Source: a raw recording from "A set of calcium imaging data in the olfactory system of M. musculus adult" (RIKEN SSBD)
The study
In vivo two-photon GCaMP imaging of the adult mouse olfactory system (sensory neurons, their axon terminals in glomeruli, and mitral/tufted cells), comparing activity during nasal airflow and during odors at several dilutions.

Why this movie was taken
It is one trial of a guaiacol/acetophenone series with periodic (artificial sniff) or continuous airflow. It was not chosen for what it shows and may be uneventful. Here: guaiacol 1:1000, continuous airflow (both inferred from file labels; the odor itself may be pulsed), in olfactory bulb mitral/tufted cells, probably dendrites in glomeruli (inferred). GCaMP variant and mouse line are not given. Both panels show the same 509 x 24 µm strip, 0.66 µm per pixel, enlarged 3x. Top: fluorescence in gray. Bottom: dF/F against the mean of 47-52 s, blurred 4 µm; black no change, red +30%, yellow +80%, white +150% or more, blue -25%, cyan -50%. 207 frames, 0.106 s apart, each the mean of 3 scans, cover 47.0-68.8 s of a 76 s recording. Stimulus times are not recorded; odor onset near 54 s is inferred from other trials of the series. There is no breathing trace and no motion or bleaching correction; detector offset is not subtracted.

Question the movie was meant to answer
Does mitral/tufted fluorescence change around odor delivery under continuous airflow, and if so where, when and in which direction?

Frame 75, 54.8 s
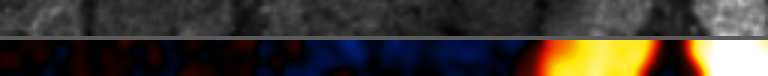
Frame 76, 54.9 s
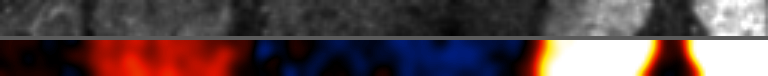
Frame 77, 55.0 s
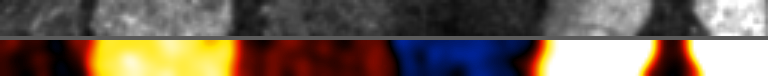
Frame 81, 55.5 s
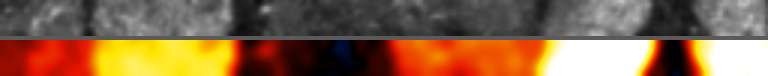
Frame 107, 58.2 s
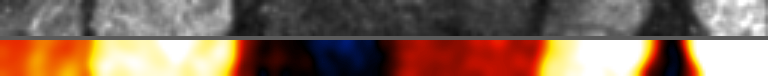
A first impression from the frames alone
Strong and weak responders take turns within each 0.6 s cycle. The frames show the third glomerulus swinging between about 75% and 160-185% with the partner and end domains, while the farther half and outermost domain peak as the strong ones trough. A whole-tissue depth shift would not reverse sign by glomerulus and spare the dark gap. Lateral inhibition paced by strong responders, or weak inputs arriving about half a cycle late, are inferred causes. Phase could then carry odor information as well as amplitude. An electronic undershoot along bright scan lines must be excluded.

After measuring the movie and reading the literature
Weak glomeruli beat opposite strong ones during odor
In one recording of mouse smell-center cells, two weakly responding patches brightened each time three strong patches dimmed, about 1.7 times a second during the odor; why they run opposite, late input or brief suppression, is not settled.

In one guaiacol trial under continuous airflow, three strongly driven mitral/tufted domains pulse at about 1.67 Hz and two weakly driven ones pulse against them. The farther half of mid-strip lags the end glomerulus by half a cycle in 9 of 9 cycles, with a swing about 30% of baseline. The outermost domain lags by 128-185 deg in 9 of 9, more weakly. Odor-free periods lack this locking.

It is unlikely to be an artefact. Phase is flat within domains and steps at borders, rhythmic motion is at most 0.023 um, and gamma does not alter the lags. One dark gap does carry a beat of the opposed sense, but about 13 times smaller. Averaging three scans limits timing to about 0.1 s, but cannot set domains of one frame in opposition.

The general claim, that strong and weak responders take turns, is not supported: exact opposition is seen in 1 of 5 trials, and no repeat of this odor and airflow was available. With acetophenone the farther half lags by 113-128 deg in 2 of 2 continuous-flow trials and 32-47 deg in 2 of 2 periodic-flow trials. The outermost domain, then strongly driven, is in phase in 4 of 4.

The cause is open. I first took the signal's staying high after the last pulse as proof of suppression. Further tests went against that for guaiacol: the excited partner domain also falls only slowly then, and a purely delayed excitation driven by the partner fits better than suppression (R2 0.90 against 0.84). In the outermost domain delayed excitation wins with 3 of 3 drivers. Still in favor of some suppression in the farther half: a 20% dip before its first rise (0 of 71 earlier values as low, though absent in 1 of 4 blocks), onset dips of 30-43% in 4 of 4 acetophenone trials, and failure of delayed excitation in 2 of 2 continuous-flow acetophenone trials, where suppression also explains little (R2 0.15-0.42). Nor is the domain always late: before odor it leads its neighbor in clean periodic air in 2 of 2 trials. I put suppression followed by delayed excitation at about 45%, delayed excitation alone at 40%. Lateral inhibition is untested, and pulsing of the odor is inferred.

The probable source, Iwata et al. 2017, could not be read. The nearest paper opened, PMC8059884, shows glomerulus-specific latencies and suppressive or biphasic input, and finds little evidence for lateral suppression. What is left is one clear example of opposed timing. Next: repeat guaiacol in both airflows with valve and flow recorded, and image glutamate together with tuft calcium.

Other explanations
- Late excitation alone, about 0.3-0.4 s behind the strong domains (about 40% in the farther half, favored in the outermost). For: first rise 0.42 s after the end glomerulus; best model for the outermost domain with 3 of 3 drivers and for the farther half with 2 of 3. Against: the first dip.
- Airflow pulsing during odor delivery (about 10%). For: the farther half follows clean periodic air (R2 0.97-0.99), and neither model explains most of its acetophenone beat. Against: the first event is a dip and lag differs between odors. No flow trace.
- Source of any suppression: lateral GABA, glutamate release or sensory neurons; not separable. PMC8059884 found suppressed M/T calcium nearly always came with suppressed glutamate.
- Electronic undershoot (under 3%). Against: the gap between bright domains beats 13 times less, another gap beats in phase, and the same pixels are nearly in phase in 75-76. For: that small beat does have the opposed sense, and 2.6% of end-domain pixels clip.
- Motion or focus (under 2%): rhythmic shift at most 0.023 um, sharp borders, no rhythm without odor.
- Averaging, excerpting or display: three-scan means every 0.106 s give about 5.7 samples per cycle, so timing finer than about 0.1 s is uncertain but a half-cycle opposition cannot be made this way between domains of the same frames. No repeated frames (minimum difference 2.93), and gamma does not alter lags. Aliasing of a faster rhythm cannot be excluded, but would apply to all domains.

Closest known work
Nearest opened: PMC8059884 (passages). Same: glomerulus-specific latencies, suppressive (7.2%) and biphasic (3.5%) glutamate responses onto M/T cells. Differs: slower suppression (below 0.5 Hz filter), no half-cycle-opposed pair in the passages read; argues most diversity is in the excitatory input.
- PMC6597857 (passages). Same: inhalation-linked M/T suppression. Differs: rare there (9% of mitral, 2% of superficial tufted responses), single artificial inhalations.
- PMC7378796 (passages). Same: preferred sniff phases differ between mitral and tufted cells. Differs: baseline breathing.
- PMC8127944 (passages): glomeruli follow odor plumes; no opposed pair in passages read.
- PMC3610170 (passages): sniff-locked M/T dynamics; no opposed pair in passages read.
- PMC6367436, PMC11908152, PMC12236928: abstract openings only.
- Iwata et al. 2017: not opened.
Left as new: one example, in one trial, of weak domains beating half a cycle from strong ones, with a lag that differs in the acetophenone trials.

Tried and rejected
- 'Missing fall after the last pulse proves suppression': withdrawn for guaiacol, because the excited partner shows it too and delayed excitation fits. It cannot be tested in 75-76, where the air rhythm continues and falls resume (ratios 1.04-1.17). In 73-74 the ratio is 0.18-0.31, but strong domains there also reach 0.07-0.25.
- Same test in the outermost domain, guaiacol: ratio 0.98, no sign of suppression.
- 'Weak responders always alternate with strong ones': 1 of 5 trials.
- A fixed late phase of this domain: rejected.
- Undershoot, motion, stray light: rejected as main cause.
- First motion script failed, rewritten. Lines cut from checks were rerun where used.
- Not run for lack of data: a repeat guaiacol trial, a valve or flow trace, glutamate or sensory-terminal imaging, GABA block.

